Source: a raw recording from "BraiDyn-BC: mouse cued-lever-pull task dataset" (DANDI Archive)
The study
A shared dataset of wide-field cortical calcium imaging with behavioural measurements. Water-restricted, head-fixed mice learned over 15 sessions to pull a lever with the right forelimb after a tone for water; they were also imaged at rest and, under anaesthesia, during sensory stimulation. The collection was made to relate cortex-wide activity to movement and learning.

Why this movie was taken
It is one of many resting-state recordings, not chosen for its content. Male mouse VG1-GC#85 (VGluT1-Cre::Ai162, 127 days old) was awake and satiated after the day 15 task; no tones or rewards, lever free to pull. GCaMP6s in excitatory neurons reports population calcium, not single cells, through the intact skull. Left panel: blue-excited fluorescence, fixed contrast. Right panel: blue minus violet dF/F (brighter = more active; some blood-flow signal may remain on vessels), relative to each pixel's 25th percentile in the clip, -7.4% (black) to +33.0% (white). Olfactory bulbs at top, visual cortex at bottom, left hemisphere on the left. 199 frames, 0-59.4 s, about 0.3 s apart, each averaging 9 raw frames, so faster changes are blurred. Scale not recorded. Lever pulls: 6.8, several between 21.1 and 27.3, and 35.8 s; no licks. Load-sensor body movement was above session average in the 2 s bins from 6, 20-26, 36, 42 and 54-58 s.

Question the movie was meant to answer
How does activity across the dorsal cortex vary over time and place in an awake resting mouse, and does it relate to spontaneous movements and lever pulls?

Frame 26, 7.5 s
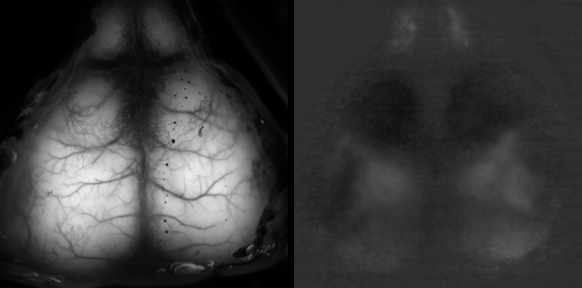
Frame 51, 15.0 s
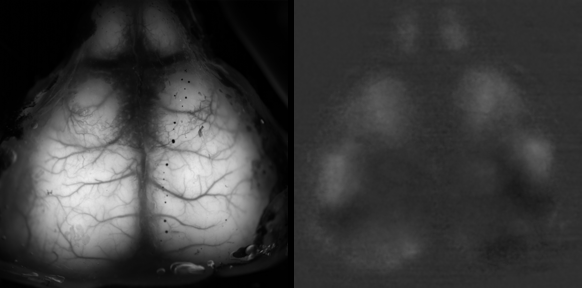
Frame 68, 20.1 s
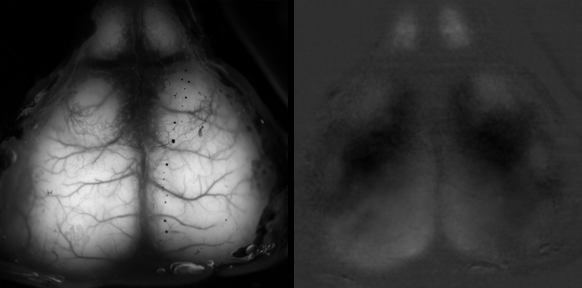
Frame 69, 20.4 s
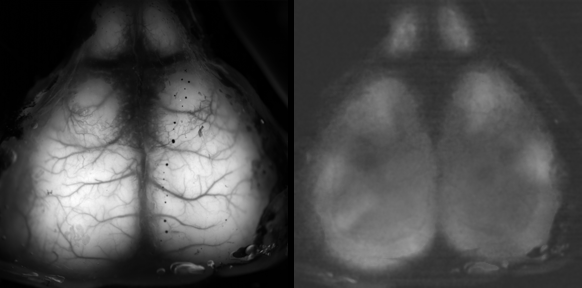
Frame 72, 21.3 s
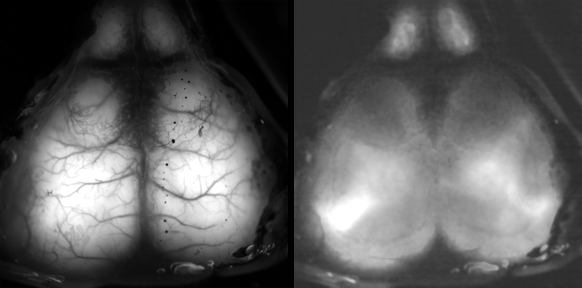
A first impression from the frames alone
Bulb state during a cortex-wide rise separates rises that lead to the parietal movement state from those that lead to frontal-lateral activity. Seen: at 6.6, 20.4, 36.0 and 42.0 s the bulbs brighten with the broad rise, only slightly at 36.0 s, and parietal activity follows. At 30.3 and 47.4 s the bulbs are dim, and paired frontal and lateral areas follow (31.8-32.1 and 48.0 s). Established: mitral and tufted cells follow sniffing in awake mice. Inference: similar-looking broad rises may be two kinds of event, one with a change in breathing and overt movement and one internally generated or facial. The bulb signal could be an early marker of which one has begun. The sample is small and the link may come only through movement. The 18.3 s rise (bulbs slightly raised, frontal-lateral outcome) and the 45.3 s rise (bulbs brighten, only weak parietal activity) fit poorly.

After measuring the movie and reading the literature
Smell-region brightening marks cortical rises with body movement
When activity rises across a mouse's cortex, the smell-processing bulbs at the front usually brighten together with body movement, and these recordings are too coarse to show that the bulbs foretell where cortical activity goes next.

The tests that would settle cause are missing: movement is known only in 2 s averages, breathing and pupil not at all. What follows is association in four resting mice, plus two task movies of one of them.

The first reader saw that broad cortical rises with bright olfactory bulbs lead to parietal and limb cortex, and those with dim bulbs to frontal-lateral cortex. In the main movie this is partly right. Bulb signal steps up at 6.6, 20.4 and 42.0 s and is low at 30.3 and 47.4 s; at 36.0 s it brightens mainly afterwards, and 47.4 s is hardly a rise. Of 14 rises found automatically, parietal activity followed 5 of 5 with bulb gain above 2% and 0 of 9 others. The reader's 6.6 s rise falls just below both cuts.

In three other resting mice the counts are 7/10 bright and 6/35 dim; in the two task movies 11/14 and 6/17.

Movement sorts resting rises well: parietal activity followed 16 of 18 moving and 2 of 41 still rises. Regressing out peak movement to 1.5 s after the rise takes the bulb's correlation from 0.50 to -0.06, 95% interval -0.27 to 0.15, whichever mouse is left out and wherever the frontal and lateral boxes sit. On average the bulb follows parietal cortex or moves with it.

Several results go the other way. Among moving rises, parietal activity followed 22/22 bright and 8/15 dim ones in all six movies (12/12 and 4/6 at rest). Larger or earlier movement in the bright ones could explain this, but I cannot test it at 2 s. With movement taken only from the rise's own bin, bulb adds slightly at rest (r=0.28, p=0.03) though not over all six movies (0.06). One mouse has a positive partial correlation of 0.44. Only three still resting rises had bright bulbs, none leading to parietal activity, so independence from movement is barely sampled. The regressed movement also overlaps the outcome window.

Image shift is tiny and neighbouring skull nearly steady, so artefact is unlikely as main cause, though residual blood flow cannot be excluded without the violet trace.

The likely biology is ordinary: moving animals are aroused and sniff, and limb cortex reports movement. Sniffing is inference, from awake bulb studies (PMC3610170; PMC7378796). The nearest opened result is the source paper's bulb-pupil match in a task session. New is only its extension to resting rises and their movement link.

I conclude that bulb brightening marks movement-linked rises; an independent, earlier bulb marker is unproven and not excluded. Unbinned load-cell and 100 Hz face video across all resting sessions would decide.

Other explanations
1. Bulb as a sign of a distinct event type, beyond movement (reader). For: points 2-4 above; in 44 resting rises in low-movement bins bulb predicts outcome (0.37, p=0.016). Against: that becomes -0.10 with later movement included; no bright still rest rise went parietal (0/3); exceptions other2 34.2, other3 12.9, other5 18.3 s, and task other4 12.6 s. About 0.17.
2. Arousal rather than movement: suggested by the source paper's bulb-pupil match; inseparable here and compatible with the best reading.
3. Artefact as main cause (residual blood flow, motion, scatter). Against: bulb-shaped bilateral signal, tiny shifts, near-still skull. For: correlated sub-pixel displacement; violet channel not separately visible; left and right bulbs agree poorly in other2 (r=0.24; 0.94-0.99 elsewhere). About 0.08.
4. Selected rises: the clean main-movie split weakens elsewhere (r 0.83 to 0.38), but the association remains.

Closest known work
Nearest: PMC12307678 (opened), same dataset: bulb follows pupil in a task session. New here: the bulb-parietal link at resting cortex-wide rises in four mice, and its overlap with movement.
PMC11136495 (opened, selected passages): walk-and-whisk versus whisk-only groups of cortical neurons in spontaneous mice; no bulb found in passages read.
PMC3610170 (opened, selected passages): awake bulb population signal modulated by sniffing without odour; no cortex.
PMC7378796 (opened, selected passages): bulb neurons lock to sniffing, awake and anaesthetised; no cortex.
PMC4976156 (abstract only): rat respiration flexibly coupled to head movement and locomotion.
PMC13326863 (abstract only): whisking bouts accompany body twitches and precede pupil dilation.
None found using the bulb to classify cortex-wide events, in nine searches of open papers.

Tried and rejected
Bulb as leader: bulb-minus-parietal half-rise lag has a positive median in all six movies (0.02-1.1 s), but 6 of 30 episodes are negative, down to -2.1 s; against the movement bins bulb is 0.3 s early in other2 and 0.3-0.9 s late in five. Across 11 lever-pull onsets in rest movies, bulb clearly rises before parietal in about one (other5 53.3 s), by eye at 0.3 s resolution; several pulls start after movement has begun, so this is weak.
Thresholds 3, 4, 5%: resting partial given peak movement 0.01, -0.06, -0.04; main alone at 3% -0.55 (p=0.03).
Pre-rise bulb level: main 0.52 (p=0.05), other rest mice 0.11, task -0.38 (p=0.04). Quiet rises: rest 0.18 (p=0.24), main -0.73 (p=0.06, N=7).
Limits: events within a mouse treated as independent, many uncorrected tests, boxes placed by eye.
Processing: subtraction and per-pixel percentile baseline could leave blood-flow residue but the bulb changes are in raw blue too; 9-frame averaging removes timing below 0.3 s and single sniffs; 60 s excerpts of one session per mouse could distort the counts.

